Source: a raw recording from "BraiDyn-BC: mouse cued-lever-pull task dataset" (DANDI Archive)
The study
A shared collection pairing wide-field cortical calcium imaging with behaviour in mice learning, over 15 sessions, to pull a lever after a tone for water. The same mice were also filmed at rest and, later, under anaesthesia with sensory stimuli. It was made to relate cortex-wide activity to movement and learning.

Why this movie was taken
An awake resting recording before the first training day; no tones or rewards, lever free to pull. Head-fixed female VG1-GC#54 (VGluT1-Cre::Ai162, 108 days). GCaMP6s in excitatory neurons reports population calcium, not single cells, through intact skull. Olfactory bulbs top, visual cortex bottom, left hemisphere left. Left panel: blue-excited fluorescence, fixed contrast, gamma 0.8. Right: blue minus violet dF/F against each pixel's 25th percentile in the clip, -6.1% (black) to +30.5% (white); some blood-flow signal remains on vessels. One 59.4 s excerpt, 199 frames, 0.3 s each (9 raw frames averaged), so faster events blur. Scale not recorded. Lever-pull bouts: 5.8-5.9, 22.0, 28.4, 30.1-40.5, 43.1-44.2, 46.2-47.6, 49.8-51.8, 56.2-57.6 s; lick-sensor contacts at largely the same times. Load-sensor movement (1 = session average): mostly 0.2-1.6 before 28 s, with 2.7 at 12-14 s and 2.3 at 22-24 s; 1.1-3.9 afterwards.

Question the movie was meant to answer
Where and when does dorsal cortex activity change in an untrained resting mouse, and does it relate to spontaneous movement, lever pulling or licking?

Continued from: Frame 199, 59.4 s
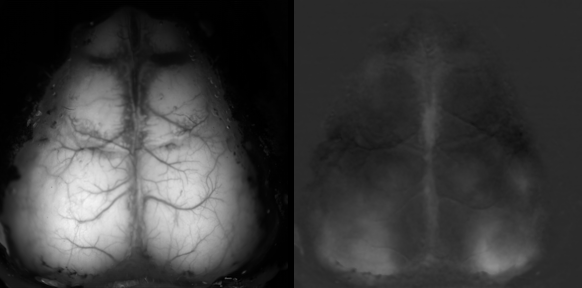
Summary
Excitatory neurons across the dorsal cortex share thalamic, callosal and neuromodulatory input, yet each area also follows its own drive. GCaMP6s showed lulls alternating with mostly bilateral bursts rather than steady activity. A brief, widespread burst at 1.5-1.8 s came without a pull. Around the first pull, frontal and lateral cortex rose (5.7-6.3 s), then the paired, probably hindlimb or trunk, patches (6.6 s). During movement without a pull, the patches rose while visual cortex was suppressed (12.9 s); visual cortex then fired strongly (15.0-15.9 s). The patches peaked at 29.7 s, just before the long bout, and stepped down as lateral, probably forelimb and whisker, cortex strengthened (31.2-31.5 s). Visual cortex switched on and off during that bout, and later activity often favoured one hemisphere (41.1, 45.6, 55.2 s). Patches and visual cortex fired together at 43.2 s, visual cortex led the rise at 49.5 s, and it fired largely alone at 53.7 and 59.4 s. These area roles are inferred from position.

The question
The movie answers this partly. Where and when activity changes is clear: the patches, visual, lateral somatosensory and frontal cortex and the bulbs vary separately. In 2 s averages, movement correlates best with probable forelimb and mouth cortex and the bulbs (r about 0.8), less with the patches (0.63-0.70) and least with visual cortex (0.3-0.4). The midline sinus follows it at 0.89, so motion or blood may add to these links. The patches rise without a pull at 12.9-13.8 s, begin before the pulls at 22.0, 28.4 and 49.8 s, and stay low for most of the long bout, so they fit posture better than lever action. Visual bursts occur with pulls (43.2, 57.0 s) and without (1.8, 10.5, 53.7 s). Lateral frontal cortex rises before only one of eight pulls (21.0 s) and is also active in a quiet spell (26.7 s), as in other resting mice (PMC10592480). Licking mostly overlaps pulling, but within the long bout visual cortex dips in the licking pauses. Few events, slow indicator decay, 0.3 s averaging and vascular or motion residue limit timing and causal claims.

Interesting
1. Visual cortex is suppressed at 12.9 s while the patches are active, then fires strongly as they fade, although both are active together at 43.2 s. Visual drive may depend on arousal or eye movement rather than on movement alone. Saccades excite mouse visual cortex even without retinal input, but occur only about three times a minute in head-fixed mice (PMC9534749), probably too few for all these bursts. The switch is clear; its cause is a guess. Pupil, eye and whisker video, repeated in darkness, would test it.

2. Visual activity becomes one-sided, and the favoured side changes (right at 45.6 s, left at 55.2 s). The left-right correlation of visual cortex falls from 0.92 before 28 s to 0.73 in the active second half, while frontal and somatosensory areas keep about 0.95 or more. In other mice visual cortex was instead less symmetric at rest than in locomotion (PMC10592480). Local recurrent firing or hemisphere-specific input may outlast shared drive. I am fairly sure of the asymmetry, unsure of the mechanism. Many sessions, with callosal or one-sided thalamic silencing, would test it.

3. The olfactory bulbs brighten with movement, often together with the patches (12.9, 28.8, 43.2 s), and follow the load sensor equally well in two other resting mice (r about 0.8). Mitral or tufted cells may respond to sniffing linked to movement. Confidence is moderate, because motion or blood flow could contribute. Recording breathing, plus imaging with a calcium-insensitive fluorophore, would separate these.

